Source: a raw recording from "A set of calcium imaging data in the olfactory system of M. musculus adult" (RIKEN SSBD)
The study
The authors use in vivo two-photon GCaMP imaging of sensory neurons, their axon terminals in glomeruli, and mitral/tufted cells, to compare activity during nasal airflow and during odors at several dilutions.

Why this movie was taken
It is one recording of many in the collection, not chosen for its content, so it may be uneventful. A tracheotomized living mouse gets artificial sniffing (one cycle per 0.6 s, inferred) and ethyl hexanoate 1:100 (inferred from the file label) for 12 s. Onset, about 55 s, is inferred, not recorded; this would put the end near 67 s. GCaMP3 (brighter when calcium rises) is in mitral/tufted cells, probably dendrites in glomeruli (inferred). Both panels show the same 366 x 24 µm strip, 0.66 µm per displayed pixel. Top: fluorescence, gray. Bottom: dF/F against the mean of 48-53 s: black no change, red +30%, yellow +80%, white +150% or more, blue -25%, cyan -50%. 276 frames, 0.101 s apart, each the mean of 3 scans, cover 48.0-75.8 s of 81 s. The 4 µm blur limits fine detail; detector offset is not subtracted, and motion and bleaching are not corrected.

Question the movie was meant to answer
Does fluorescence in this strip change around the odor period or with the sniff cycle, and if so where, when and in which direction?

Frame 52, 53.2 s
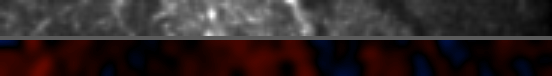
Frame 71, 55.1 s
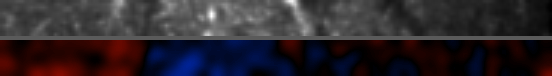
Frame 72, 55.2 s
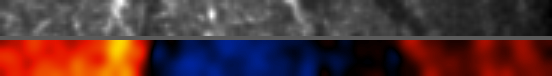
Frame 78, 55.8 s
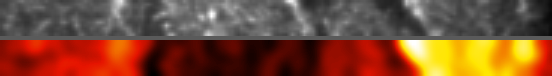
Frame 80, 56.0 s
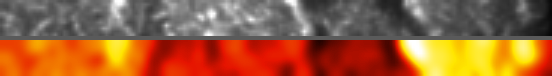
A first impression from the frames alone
Odor reverses the sniff-cycle order of two neighbouring glomeruli, and the order reverts after odor. By the earlier measurements, the flank's faint pre-odor ripple (about 2%) crests about 0.1 s after the bright territory. During odor the flank pulses to 40-50% and crests about 0.1 s before it, and after odor it trails again. The bright territory keeps its timing, so the flank itself advances by about a third of a sniff. Inference: odor-driven receptor input arrives earlier in the sniff than the airflow-driven input it replaces, or local inhibition truncates the late part of the flank's cycle. Either would let odor set glomerular order within a sniff. A larger, steeper transient can also crest earlier without earlier input, so peak time alone is not enough. The shift is only about two frames.

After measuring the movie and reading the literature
Odor flips which neighbouring glomerulus peaks first
In one field of a mouse's smell centre, a weakly active patch that normally peaks about a tenth of a second after its bright neighbour in each artificial sniff peaks about a tenth of a second before it while the odor is on, then goes back, in all four recordings of that field.

What could not be tested comes first. These movies hold no sniff trace, no receptor-terminal signal, no drug and no blank or other-odor trial, so the cause of the change is open. All four recordings are one field, one odor and one dilution.

Each artificial sniff, every 0.6 s, makes the bright central glomerulus brighten and dim by about a tenth. Its left neighbour hardly moves until odor arrives, then pulses strongly, and its place in the sniff changes. It trailed the bright glomerulus in 40 of 40 sniffs before odor, 0 of 60 during odor and 42 of 48 after. The mean lag is +0.11, -0.09 and +0.12 s, with the same signs in 4 of 4 movies. The weak ripple stands about twelvefold (before) and sevenfold (after) above off-frequency noise once movies are combined; after odor it is marginal in any single one, and the six wrong-signed sniffs all fall there. Ripples of known timing added to real pre-odor noise were recovered correctly.

The way the movie was made is an unlikely source. Averaging and blurring act on both territories in the same frames, and neither the display curve nor the choice of rows alters the sign. Light leaking from the neighbour would have no lag, and subtracting it lengthens the off-odor lag; removing sniff-locked motion changes little. The ripple follows local brightness, though a small diffuse share remains possible. A simulated indicator given larger bursts at fixed timing barely shifts phase.

Rise order reverses with peak order in 4 of 4 movies, although the main movie's pre-odor interval just includes zero. Cutting off the late response is therefore not enough by itself. The bright glomerulus moves slightly later during odor, so the flank accounts for most, not all, of the change.

The simplest reading, inferred, is that odor adds a strong drive arriving earlier in the sniff than the weak airflow-driven one. What odor adds has nearly the phase that is seen, so the late ripple may persist beneath it; advance or replacement is not shown. Receptor input and release of inhibition are not separated.

The record has no paper text. The likely source, Iwata and colleagues 2017 (reference), could not be opened; its title and the label Fig5-S5 suggest that it shows this. The nearest paper opened reports a mean odor-evoked advance of about 60 ms in putative mitral cells. What is left beyond it is the reversal between two neighbouring glomeruli and its return, in one pair. It is real and repeatable, but probably an instance of what the authors set out to show.

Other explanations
1. Release from baseline inhibition advances mitral firing (putative mitral cells in PMC7378796). Same direction; mean there about 62 ms, here about 165-200 ms. Not testable here; about 15%.

2. Local inhibition cuts off the late part of the cycle. Alone it predicts an earlier fall with unchanged rise; rise order reverses in 4 of 4, though two harmonics describe the rise only coarsely. About 5% as sole cause.

3. Diffuse out-of-focus signal supplies the off-odor ripple. Against: ripple follows local brightness in the flank (r=0.63 before, 0.70 after) with no positive intercept. For: against the odor-ripple map a small positive pre-odor intercept remains (0.0018 of 0.0064; none after), and the lag differs slightly between bright and dim parts. About 7% as main source.

4. Light leaking from the bright neighbour. It would have zero lag; subtracting 5-15% of the neighbour lengthens the off-odor lag. For a small leak: lag is mostly shorter near the border. About 1% as sole cause.

5. Sniff-rate motion. Apparent sniff-locked shifts are under 0.18 display pixel; regressing them out leaves +0.095 to +0.110, -0.079 to -0.092, +0.086 to +0.130 s. About 1%.

6. Indicator nonlinearity: toy model at most 0.004 s. About 1%.

7. Display, averaging or excerpting. Three-scan averaging and smoothing act alike on both territories in the same frames and periods, so cannot reverse their order. Leaving the gamma in, or using upper or lower rows alone, gives the same signs in 4 of 4. No duplicated frames, about 0.03% saturated pixels. Bleaching and drift are slow and were fitted out. Effectively excluded.

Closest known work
Nearest paper opened: PMC7378796. With excitatory odors, putative mitral cells advance firing (206.7 against 268.6 ms) and putative tufted cells keep their timing (160 against 150 ms, n.s.); it cites Fukunaga 2012 and Igarashi 2012 for mitral phase advance. Same: odor advances the sniff phase of some output neurons. Left as new relative to it: a glomerulus-scale reversal between two neighbours, and its return after odor.

Iwata et al. 2017 (no PMC id found; not opened): probable source, by title the same phenomenon, so even that remainder may be reported there.

PMC8059884 (passages opened): excitatory input to M/T cells differs in inhalation latency, and it cites glomerulus- and odorant-specific receptor-input latencies. Differs: glutamate imaging, no off-odor ripple compared in passages read.

PMC6597857 (passages opened): artificial-inhalation imaging; diverse latencies, rare clean-air responses. Differs: no air-to-odor phase shift in passages read.

PMC13116878 (passages opened): cites earlier work for airflow responses in about half of glomeruli. No odor phase shift in passages read.

PMC8369031 and PMC10957668 (passages opened): reviews, no matching result in passages read.

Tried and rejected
Tests that could have removed the effect and did not: motion regression, leak subtraction, indicator simulation, gamma left in, half the rows, single sniffs, injected ripples.

Measurements against or weakening the reading:
- Post-odor ripple is marginal in single movies (1.1-1.9x the largest off-frequency value), and 6 of 48 post-odor sniffs have the wrong sign.
- FOV1_2 falls to near-zero lag for a few cycles after odor, and two movies wrap briefly (sliding windows).
- Main movie's pre-odor rise difference includes zero.
- A small diffuse component of the flank ripple is not excluded.
- The bright territory moves about 0.03 s later.
- The odor-period lead shrinks from about -0.10 to -0.08 s over the exposure in 4 of 4.
- One replicate, FOV1_4, first failed the noise test (0.7x) because its odor starts about 0.3 s earlier, inside my first window; the corrected window gives 2.2x.

Not used: columns 330-390, whose ripple is weak and unstable in odor and post periods. Number of sniffs to switch: not claimed, because the onset step distorts phase. Survival of the late component under the odor pulse: not resolvable.

